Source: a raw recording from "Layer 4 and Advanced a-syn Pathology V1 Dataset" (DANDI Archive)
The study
Alpha-synuclein preformed fibrils, which seed Lewy-like aggregates, were injected into mouse primary visual cortex (V1), and neuronal calcium was imaged there in vivo months later. The collection follows layer 4 activity at 3-6 months and, in another mouse line, activity at an advanced stage of pathology.

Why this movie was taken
It is one of many runs, not chosen for its content, and may be uneventful. It shows V1 of live Scnn1a-Cre:GCaMP8s mouse 1160, 5 months after injection; whether it received fibrils or was a control is not stated. The run is labelled DG, read as drifting gratings; stimulus times are not stored. Two-photon GCaMP8s, mainly in layer 4 excitatory neurons, brightens when they fire and does not label aggregates. Left: fluorescence, fixed contrast. Right: same field, dF/F above each pixel's 30th percentile, 0% (black) to +87% (white); speckle is noise, embossed edges are motion. The 59.6 s excerpt has 150 frames, 0.4 s apart, each averaging four 10 Hz raw frames (346-945 of 1500), so brief events are blurred. Frames were rigidly aligned and smoothed; bleaching is uncorrected. Scale unknown; the picture may be rotated or mirrored.

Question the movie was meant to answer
Which cells, if any, change in brightness during this run, when, and are any changes shared between cells?

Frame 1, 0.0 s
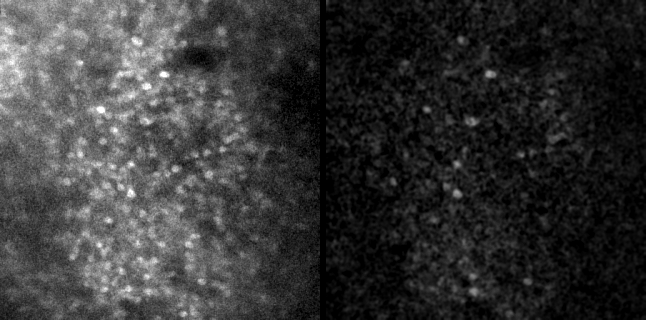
Excitatory layer 4 neurons of mouse V1 make up most of this field: small, densely packed cell bodies that receive visual input from the thalamus and pass it mainly to the upper cortical layers. When one fires, calcium enters through voltage-gated channels, binds GCaMP8s and brightens the cell; pumps and buffers then clear the calcium. In healthy V1, a drifting grating usually drives subsets of neurons according to its orientation and position, so activity should be selective. Fibril-seeded alpha-synuclein aggregates could disturb synapses or excitability, but this mouse's treatment is unstated and GCaMP8s does not show aggregates.

At this moment activity is sparse. About a dozen scattered somata stand above their own baselines in dF/F, while most of the many visible cells stay near theirs. One active cell in the close-up forms a ring, as expected if the indicator fills cytoplasm around a dim nucleus. Some bright cells in the fluorescence view show little dF/F, so resting brightness probably reflects indicator level or steady calcium as well as firing. The dark oval gap is probably a blood vessel. Because these cells are already raised at the start, their onsets are unseen, and one frame cannot separate a shared visual response from coincident spontaneous firing.

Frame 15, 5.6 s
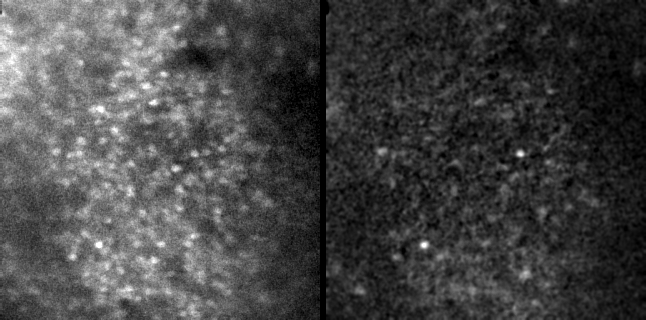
The active set of layer 4 neurons turns over within a few seconds, and cells join at different times rather than together. Of two neighbouring central neurons already active at the start, the lower one roughly doubles its response by 1.2 to 1.6 s, and both are near baseline by 5.6 s. A left-hand neuron and a lower-left one strengthen by about 1.6 s and fade from 3.6 s. A neuron to the right of the central two, only weakly raised at first, rises sharply between 2.0 and 2.8 s. Another in the lower part of the field first stands out at 3.6 s and strengthens by 4.8 s.

The last two remain bright at 5.6 s. After visual responses in V1, jGCaMP8s falls by half in about 0.14 s, and within 0.7 s even in the slowest cells [PMC10060165], so these cells probably kept firing. Staggered onsets fit neurons tuned to different stimuli or positions, but also spontaneous activity.

The grainy rise across the tissue at 5.6 s raises dim and bright regions by similar fractions and largely preserves cell detail, so it is mainly a change in overall brightness and not evidence of synchrony. Haze in the lower tissue is stronger than elsewhere and could be local neuropil activity.

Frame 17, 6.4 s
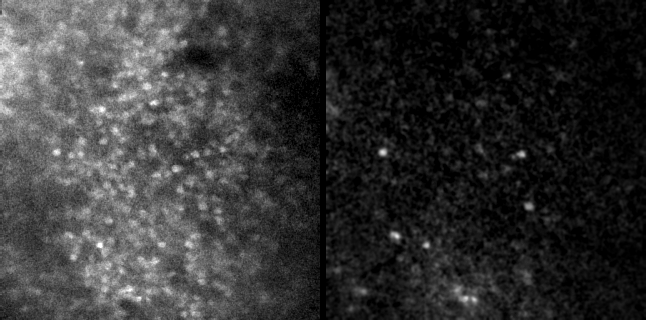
A new group of layer 4 neurons becomes active almost together, while the two that dominated before hold at a level they had already fallen to by 5.6 s. The left-hand cell, faint at 5.6 s, is strongly raised by 6.0 s. A cell below the right-hand active neuron appears at 6.0 s and persists. A third, just left of the lower neuron, and a tight cluster near the bottom edge rise mainly between 6.0 and 6.4 s. These overlapping onsets, within about 0.8 s, contrast with the earlier one-by-one recruitment and could reflect shared thalamic drive, perhaps from a new grating. The group is small, so a chance overlap or spontaneous co-activation fits too.

Haze around the bottom cluster probably comes from local neuropil or out-of-focus cells. The widespread grainy rise fades by 6.4 s while these cells brighten, so a field-wide brightness change cannot explain them. The same fall in overall brightness makes the two older cells look dimmer than they are: relative to the tissue they barely change between 5.6 and 6.4 s, which suggests continued firing at a reduced rate.

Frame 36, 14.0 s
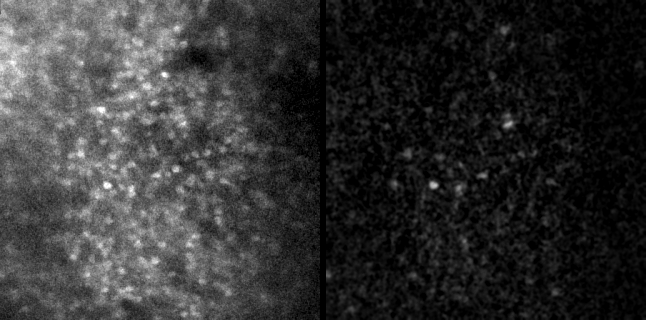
The group of layer 4 neurons that fired around 6.4 s falls quiet, and different cells take over in succession. The group loses its calcium gradually: the left-hand cell and its lower companion still hold over half their peak at 7.6 s and about a third to a half at 8.8 s, although a drop in overall brightness makes the field look emptier. The right-hand neuron stays weakly raised throughout. Two other cells, faint at 8.8 s, belong to a scattered set that peaks around 9.6 to 10.4 s and has mostly faded by 11.6 s.

One left-central neuron then fires strongly, going from baseline at 12.0 s to a strong response at 12.4 s, when it is already the clear maximum. It has begun to dim by 13.6 to 14.0 s, while an upper-right neuron active since 12.8 s stays raised and several weaker cells join.

Alternating quiet and active periods with changing membership would suit successive gratings driving differently tuned cells, but spontaneous activity is not excluded. Overall brightness is high at 9.6 to 10.4 s and low at 10.8 to 11.6 s, which exaggerates the contrast between the active and quiet periods, but it cannot produce the single strong response.

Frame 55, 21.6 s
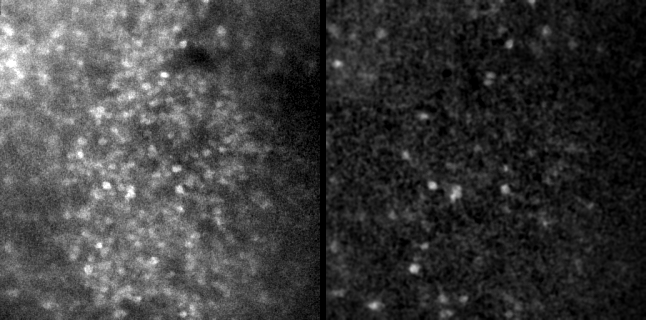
Layer 4 activity passes through one dominant neuron and then spreads to many cells. A neuron beside the presumed vessel, near baseline at 14.0 s, is active by 15.2 s, peaks around 16.4 s and fades through 17.6 to 20.4 s. No other visible cell matches its rise, which suggests cell-specific drive, though stimulus-evoked and spontaneous firing both fit. Meanwhile the upper-right neuron falls quiet.

Two adjacent left-central neurons stay weakly raised for most of the interval, then brighten at 21.6 s, suggesting continued or repeated firing rather than one brief burst. A left-edge neuron and a lower-left neuron are both active by 19.2 s; the first persists, while the second dims and brightens again.

By 21.6 s about fifteen scattered somata are raised, the broadest co-activation since about 10 s, as a common visual input or a change in arousal could produce. The tissue also brightens by about 16% between 20.4 and 21.6 s. That rise is similar in dim and bright regions and the cells stay sharp and in place, so it is a change in overall brightness rather than refocusing. It exaggerates the apparent number of active cells, but the left-central and lower-left neurons gain more than it can explain.

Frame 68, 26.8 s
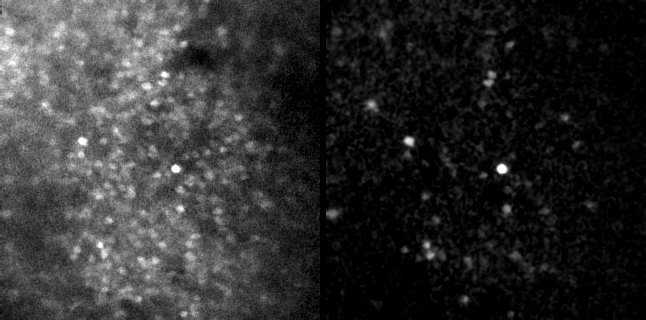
A small group of layer 4 neurons replaces the 21.6 s set, and its members start in sequence but stay active together. A neuron at the upper left margin of the vessel, rising since 21.2 s, is well raised from 22.0 to 23.6 s and stays up at a lower level. A central neuron, near baseline at 21.6 s, fires strongly by 22.4 s and remains the brightest cell at most later moments. A right-hand neuron joins at 22.8 s. A neuron two cells below the central one and a lower-left neuron are strong by 23.2 to 23.6 s, when a left-central pair also switches on. Meanwhile the adjacent pair that was bright at 21.6 s fades.

The central neuron and the upper cell of the new pair stay strongly raised to 26.8 s, longer than GCaMP8s decay alone should allow, so they probably kept firing. The others decline to different degrees but most remain above baseline. This overlap would suit a maintained visual drive shared by a few cells, but spontaneous firing fits too.

Overall brightness drops by about a tenth at 26.8 s while the central neuron brightens again, so this is probably a renewed burst. The nearer vessel-side neuron and a few cells toward the left edge are newly raised, suggesting another turnover is beginning.

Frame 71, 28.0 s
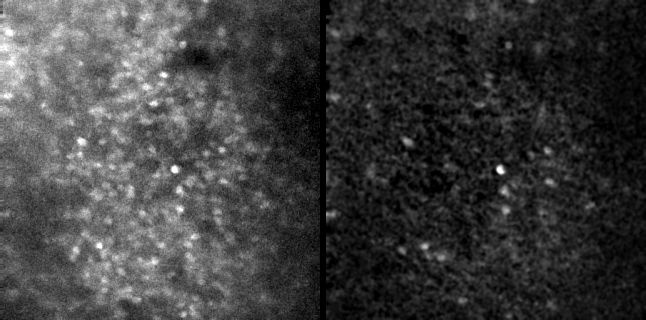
The central layer 4 neuron stays strongly active while its weaker companions change. It still appears near or at the display ceiling at 28.0 s, about 5.6 s after its strong rise, so it has probably kept firing, although small changes in its rate would be hidden. The upper neuron of the left-central pair, which had shared this long activity, dims through 27.6 and 28.0 s, so their drive or firing now differs.

The cell just below the central neuron, only a faint ring at 27.2 s, and a cell to its right rise together by 27.6 s and remain raised, with a weaker second neighbour. This could be a small group sharing visual input, or spontaneous co-activity. The cells near the left edge and below the vessel mostly fade instead of leading the turnover suggested at 26.8 s.

The broad rise at 28.0 s brightens dim and bright tissue by similar fractions while cells stay sharp, so it is mainly a change in overall brightness. The cells are slightly displaced, however, and this small movement could exaggerate the weaker changes.

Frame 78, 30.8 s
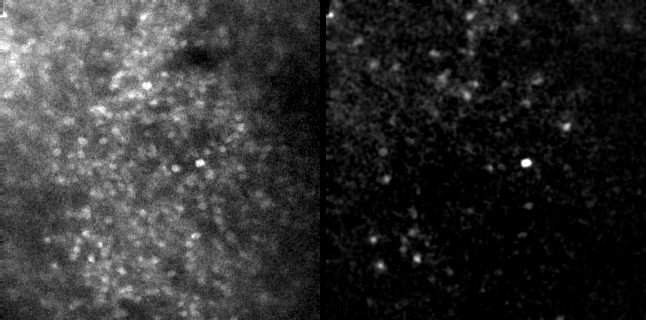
The long-active central layer 4 neuron stops firing strongly, and a near neighbour on its right takes over. The central cell is still bright at 28.4 s, has dimmed sharply by 28.8 s and stays only weakly raised from 29.6 s. It remains visible in the fluorescence view once the image sharpens again, so calcium clearance explains this better than loss of focus. The neighbour is only modestly raised at 29.6 s, reaches the display ceiling by 30.0 s and remains there at 30.8 s, so it probably keeps firing. This handover could reflect differently tuned cells meeting a new grating, but spontaneous firing fits too.

The cells below and right of the central neuron also fade. Several lower-left and left-hand neurons are already raised by 29.2 s, and a looser set left of and below the vessel follows to about 30.4 s. This is a dense burst of shared onsets and could mean common drive. But it comes directly after a blurred frame at 28.8 s, and the pattern of steady, quiet cells also changes at that moment and does not return by 30.8 s. A small lasting change in imaging depth could therefore have brought some of these cells into view. The neighbour's continued climb after the image is sharp is the firmest sign of real firing.

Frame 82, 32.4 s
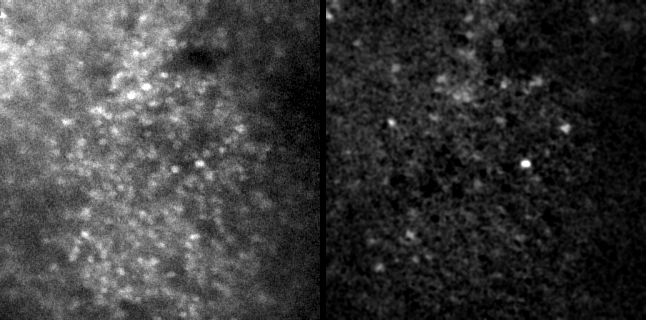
The layer 4 population quiets while the neuron that took over near the centre keeps firing, probably at a lower rate by 32.0 s. It is still bright about 2 s after reaching the display ceiling, longer than a single brief burst should last, but it looks smaller and dimmer at 32.0 s. Much of the loose set left of the vessel and the lower-left neurons fade through 31.2 to 32.0 s, as expected if their shared drive ended and calcium was cleared, although a simultaneous drop in overall brightness makes the field look emptier than it is.

One left-central neuron goes the other way: weakly raised at 30.8 s, it strengthens through 31.2 and 31.6 s and stays active. It rises while the background falls, so this is probably real, cell-specific firing, either visually evoked or spontaneous.

At 32.4 s the whole field brightens abruptly by 14 to 19%, in dim and bright tissue alike and without blurring, with only a slight shift of the cells. This is mainly a change in overall brightness rather than refocusing. Relative to the tissue, neither active cell gains anything, so their apparent brightening is not new firing.

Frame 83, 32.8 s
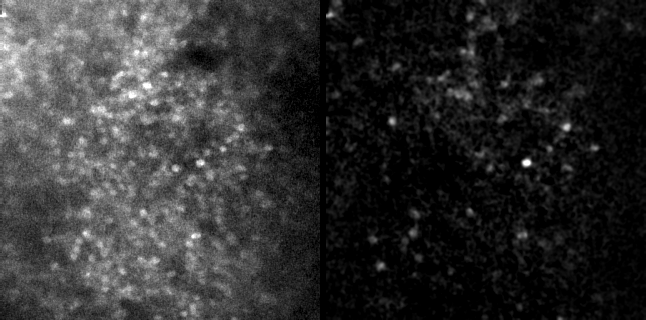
The dominant central layer 4 neuron remains strongly active as the field-wide rise of 32.4 s mostly collapses within 0.4 s. The central cell, the left-central neuron and a neuron up and to the right of the central cell all stay raised against the darker background, and relative to the tissue none of them dims, so their signals are not part of that change. Calcium left from earlier firing could account for some of this over so short a step.

A neuron farther to the right switches on against the falling brightness, from near baseline at 32.4 s to clearly raised at 32.8 s, which is the best evidence of new firing in this step. The lower neuron below the centre also starts to rise.

The patch below and left of the vessel persists and now resolves into several small spots, as local somatic or neuropil activity would. Other scattered cells, mainly lower-left, stand out weakly. They could be the start of another shared response, but a single frame cannot separate weak new firing from the slight shift of the cells.

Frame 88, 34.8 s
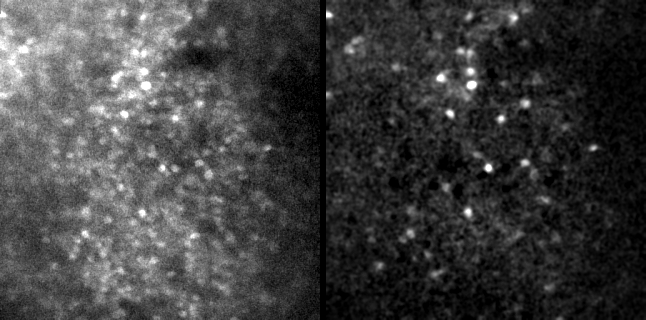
Layer 4 now recruits a new group of neurons over about 1.5 s, mostly left of and below the vessel, as the old dominant cell winds down. The right-hand neuron that appeared at 32.8 s climbs to one of the strongest responses by 33.6 to 34.0 s. A neuron below the vessel joins strongly at 33.2 s. One in a short chain left of the vessel is raised by 33.2 s and strong by 33.6 s, along with a neuron left of the central cell that keeps strengthening to 34.4 s. Three more near the chain emerge at 34.0 s and are strong by 34.4 s. A lower neuron, modestly raised since 33.2 s, brightens sharply at 34.8 s.

The first cells rise while the background is near its lowest, so this is probably real firing. Overlapping, sustained responses suggest shared drive, perhaps a new grating, but the onsets are spread out enough that spontaneous activity or chance overlap fits too. The background climb from 34.0 s may inflate the later onsets.

The old central neuron dims clearly by 34.8 s, and the left-central and upper-right cells fade, against that rise. The weak lower-left cells seen at 32.8 s did not lead this response.

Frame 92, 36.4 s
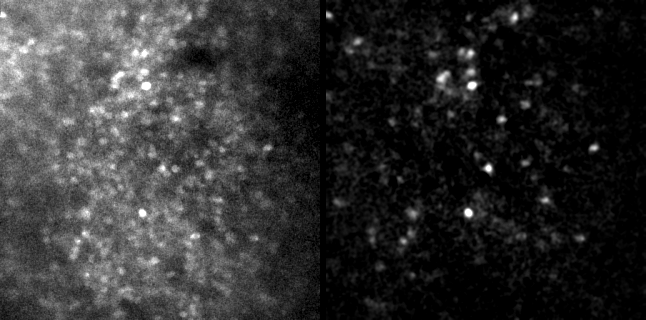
The layer 4 group recruited around 34 s now splits: most members keep firing while a few fall quiet. The lowest neuron of the left-of-vessel chain, the neuron left of the old central cell, the lower neuron that rose at 34.8 s and the cell cluster left of the chain all stay bright for the full 1.6 s, so they probably keep firing. By contrast, the cell below and left of the chain fades steadily from 35.2 s to about half its response, the chain cell just above the persistent one weakens modestly, and the old central neuron fades further. Members of one co-active group therefore differ in response duration, as adaptation or different tuning could produce under a shared drive.

An upper chain cell strengthens gradually through 35.6 to 36.4 s. Two neurons toward the right also change: one rises steeply by 35.6 s, and the one near the edge, which had been active since 33 s, brightens again at 36.0 s, so recruitment is still staggered and at least one cell responds twice. Overall brightness falls sharply at 36.4 s, which deepens the apparent dimming of some cells, yet the lower neuron stays at the display ceiling, supporting cell-specific activity. Haze around the chain may be neuropil or out-of-focus cells.

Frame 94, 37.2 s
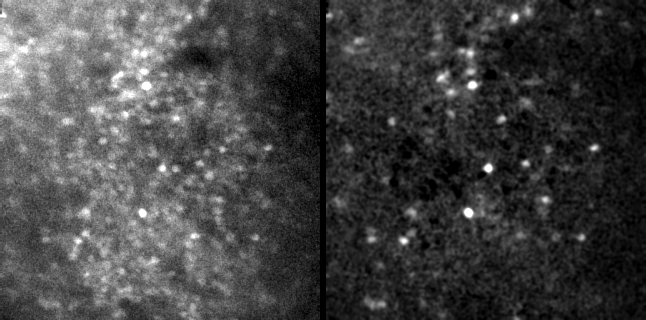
Three members of the layer 4 group recruited around 34 s keep firing: the lowest chain neuron, the neuron left of the old central cell and the lower neuron all stay near the display ceiling. All have now been strongly raised for over 2 s, so sustained or repeated firing is more likely than slow calcium clearance. The cell cluster left of the chain and the upper chain cells weaken modestly, so the split within this group continues.

A left-central neuron strengthens slightly from 36.8 s, and by 37.2 s a lower-left neuron has risen clearly, more than the tissue around it, so it is probably firing anew. A cell below the chain's left-hand cluster and a faint pair near the bottom edge stand out only weakly. The whole field brightens by 11 to 16% between 36.4 and 37.2 s, in similar proportion everywhere and without loss of cell detail, which points to a change in overall brightness rather than refocusing. It accounts for much of these weaker onsets and of the old central cell's slight rebound. The dark patches in the left-central tissue have been visible whenever the field was bright since about 34.8 s. They mark places below their own usual level, from reduced resting calcium or a small change in imaging depth.

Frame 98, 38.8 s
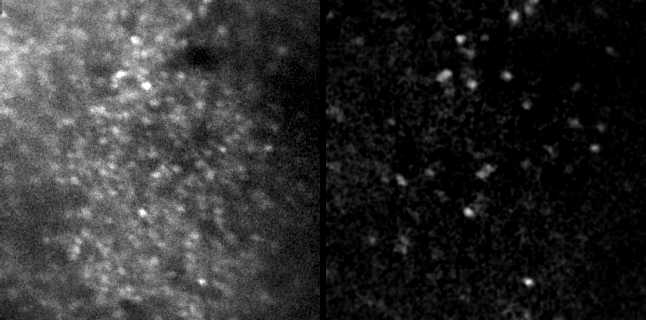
Two of the three layer 4 neurons that dominated since about 34 s wind down, and a scattered set of other cells takes over. The lowest chain neuron dims from 38.0 s, and the neuron left of the old central cell falls from 38.0 s to less than half its former response by 38.8 s, as expected if firing slows and calcium is cleared. The lower neuron holds most of its response to 38.8 s, so it probably keeps firing. As the neuron left of the old central cell dims, an adjacent neighbour rises at 38.4 s and stays up, turning the spot into an elongated pair. One touching cell thus replaces the other.

The newcomers overlap: a neuron near the bottom edge, faint at 37.6 s, and one just below the vessel are strong by 38.0 s, alongside weaker left-central cells. The cluster left of the chain stays moderately active. These near-common onsets could reflect a new grating or spontaneous co-activity.

At 38.8 s overall brightness falls and cell detail blurs, so brain motion or a focus change probably exaggerates the dimming. Yet the bottom neuron stays bright, and an upper cell just above the chain's left side, emerging at 38.4 s, strengthens, supporting cell-specific firing.

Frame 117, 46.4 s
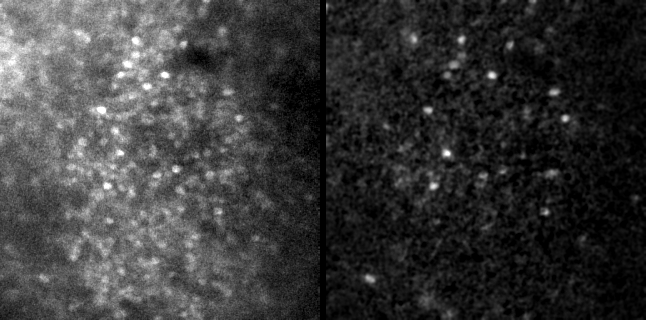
Layer 4 activity narrows to a few neurons, then spreads to a new group. The lower neuron loses about half its response by 40.4 s and is quiet by 42.0 s, and the bottom-edge neuron is weak by 41.2 s, consistent with reduced firing and calcium clearance. A neuron at the vessel's upper left margin is raised by 40.0 s, dominates from about 40.4 to 44.0 s, then fades. This long elevation suggests sustained or repeated firing, and its rise against an unusually dark background argues against a field-wide artefact. The upper cell that emerged at 38.4 s, left of the vessel, also stays raised throughout, so at least two cells hold activity for many seconds.

From 44.0 to 45.2 s, another vessel-side neuron, two toward the right and a lower-left-central neuron brighten strongly, while a left-central cell completes a slower rise begun by 41.2 s. By 46.4 s another left-central neuron has become one of the brightest and a lower-left cell joins. Overlapping but staggered recruitment could reflect a grating reaching differently tuned cells, or spontaneous firing. The rising overall brightness may inflate weaker responses, but cannot explain the vessel-margin neuron's simultaneous decline.

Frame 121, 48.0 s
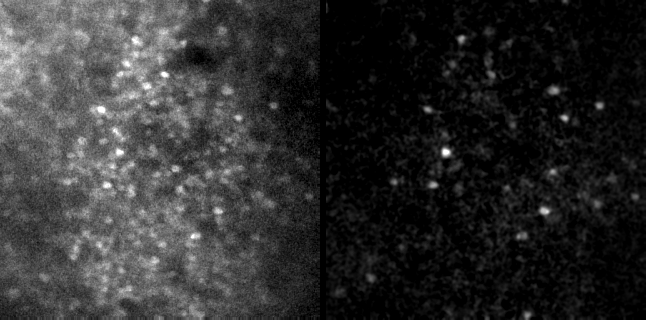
Layer 4 activity moves from the broad 46.4 s group to a smaller set, as some members wind down while others keep firing and new cells join further right. The brightest left-central neuron reaches the display ceiling by about 47.2 s and stays there, so it probably fires repeatedly, and a second left-central neuron holds a steady response beneath it. The vessel-side neuron, an upper-left cell and the lower-left cell fade at different rates, consistent with reduced firing and calcium clearance, while the long-active cell left of the vessel weakens only slowly. The two right-hand neurons strengthen to about 46.8 to 47.2 s, then decline.

A neuron farther right, faint before, strengthens from 46.8 s, and one lower right of centre brightens mainly from 47.2 to 47.6 s. Both rise as the background falls, supporting cell-specific firing. This staggered turnover could reflect different tuning or adaptation to a grating, but spontaneous activity fits too.

At 48.0 s a cell below that lower-right neuron appears, but the left-side tissue darkens while faint haze grows at lower right. A focus shift could contribute to this uneven change, so that onset is less certain.

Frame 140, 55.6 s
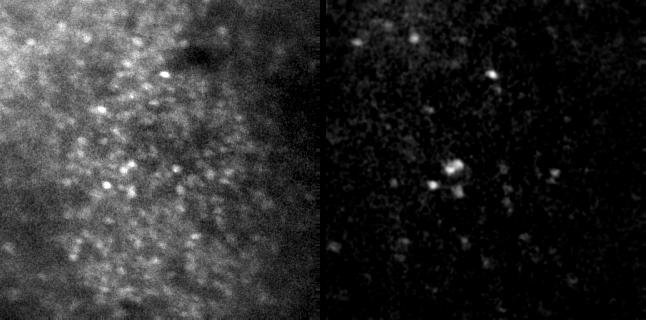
Layer 4 activity shifts from the right-hand cells to a compact left-central cluster that builds up over several seconds. The earlier dominant neuron stays strongly raised, with a renewed peak around 51.2 s, and only fades from 52.4 s, becoming weak by 54.4 s, as expected if firing slows and calcium is cleared. The uncertain cell below the lower-right neuron becomes strong by 48.4 s and remains bright to 49.2 s against a darker background, so its 48.0 s onset was probably real; it then fades slowly.

A neuron just below the old dominant cell appears by 51.6 to 52.0 s, while a left neighbour, modestly raised since 48.0 s, becomes strong by 53.2 s. Another cell below brightens from 53.6 s and a third touching the new neuron by 54.4 s, and the group is still active at 55.6 s. Such prolonged, overlapping activity suggests repeated firing under shared local or visual drive, but spontaneous firing and mixed signal between touching cells remain possible.

A neuron on the vessel's lower left side is raised from 50.4 s. The upper-left cells at 55.6 s are less certain, because haze and altered cell outlines there suggest refocusing.

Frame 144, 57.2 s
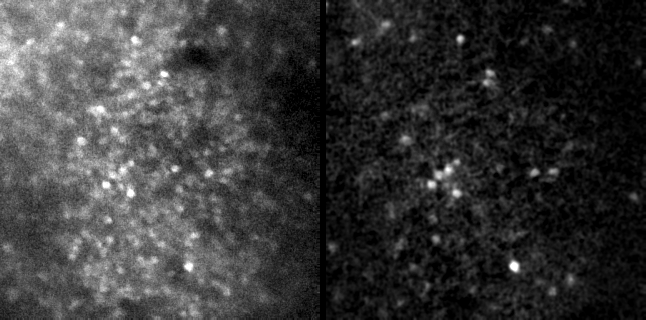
The compact left-central layer 4 cluster winds down, then partly re-forms with a different balance of members. Its touching pair dims through 56.0 to 56.8 s, consistent with slower firing and calcium clearance, while the left neighbour stays raised throughout. By 57.2 s the cell below brightens and one between the left neighbour and the pair, faint at 56.8 s, stands out. Renewed shared drive could do this, but the background rises in the same step and cell outlines sharpen, so refocusing probably contributes.

Other cells join separately. The inner cell of a right-hand pair and a neuron left of the vessel are strong by 56.4 s against a dark background, so their firing is probably real. A lower neuron, barely visible at 56.4 s, reaches the display ceiling by 57.2 s, far outpacing the background. Meanwhile the vessel-margin neuron fades. Such staggered turnover fits differently tuned cells or spontaneous firing.

Two upper-left cells doubted at 55.6 s remain visible after the haze thins, making real activity there more likely.

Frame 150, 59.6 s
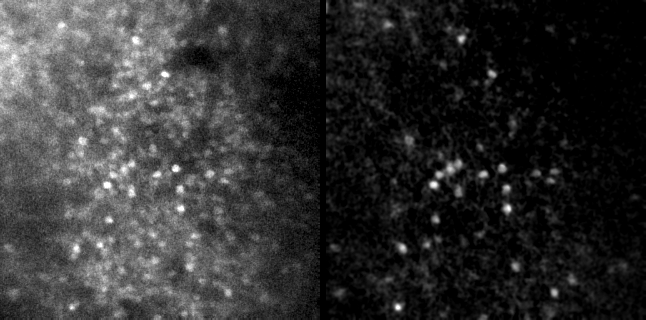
Layer 4 recruits more neurons in staggered steps while the left-central cluster stays active. A neuron near the bottom edge, to the right of the bright lower cell, switches on abruptly at 57.6 s. A neuron just right of the cluster and the inner right-hand cell rise by 58.0 s. A central cell between them, first a faint ring of cytoplasmic GCaMP8s, becomes strong at 58.8 s with another below it, and a cell between these two follows at 59.2 s. A lower-left neuron strengthens by 58.8 s and a bottom-left one by 59.2 s.

The background falls from 58.8 s, so these later onsets are probably real firing. The cluster's persistence likewise supports real activity in its re-formation at 57.2 s, although the cell below it fades. The lower neuron dims over about 2 s, consistent with slowing firing and calcium clearance. Overlapping recruitment suggests partly shared drive, visual or spontaneous, but most cells never join, so the excerpt ends without population-wide synchrony.

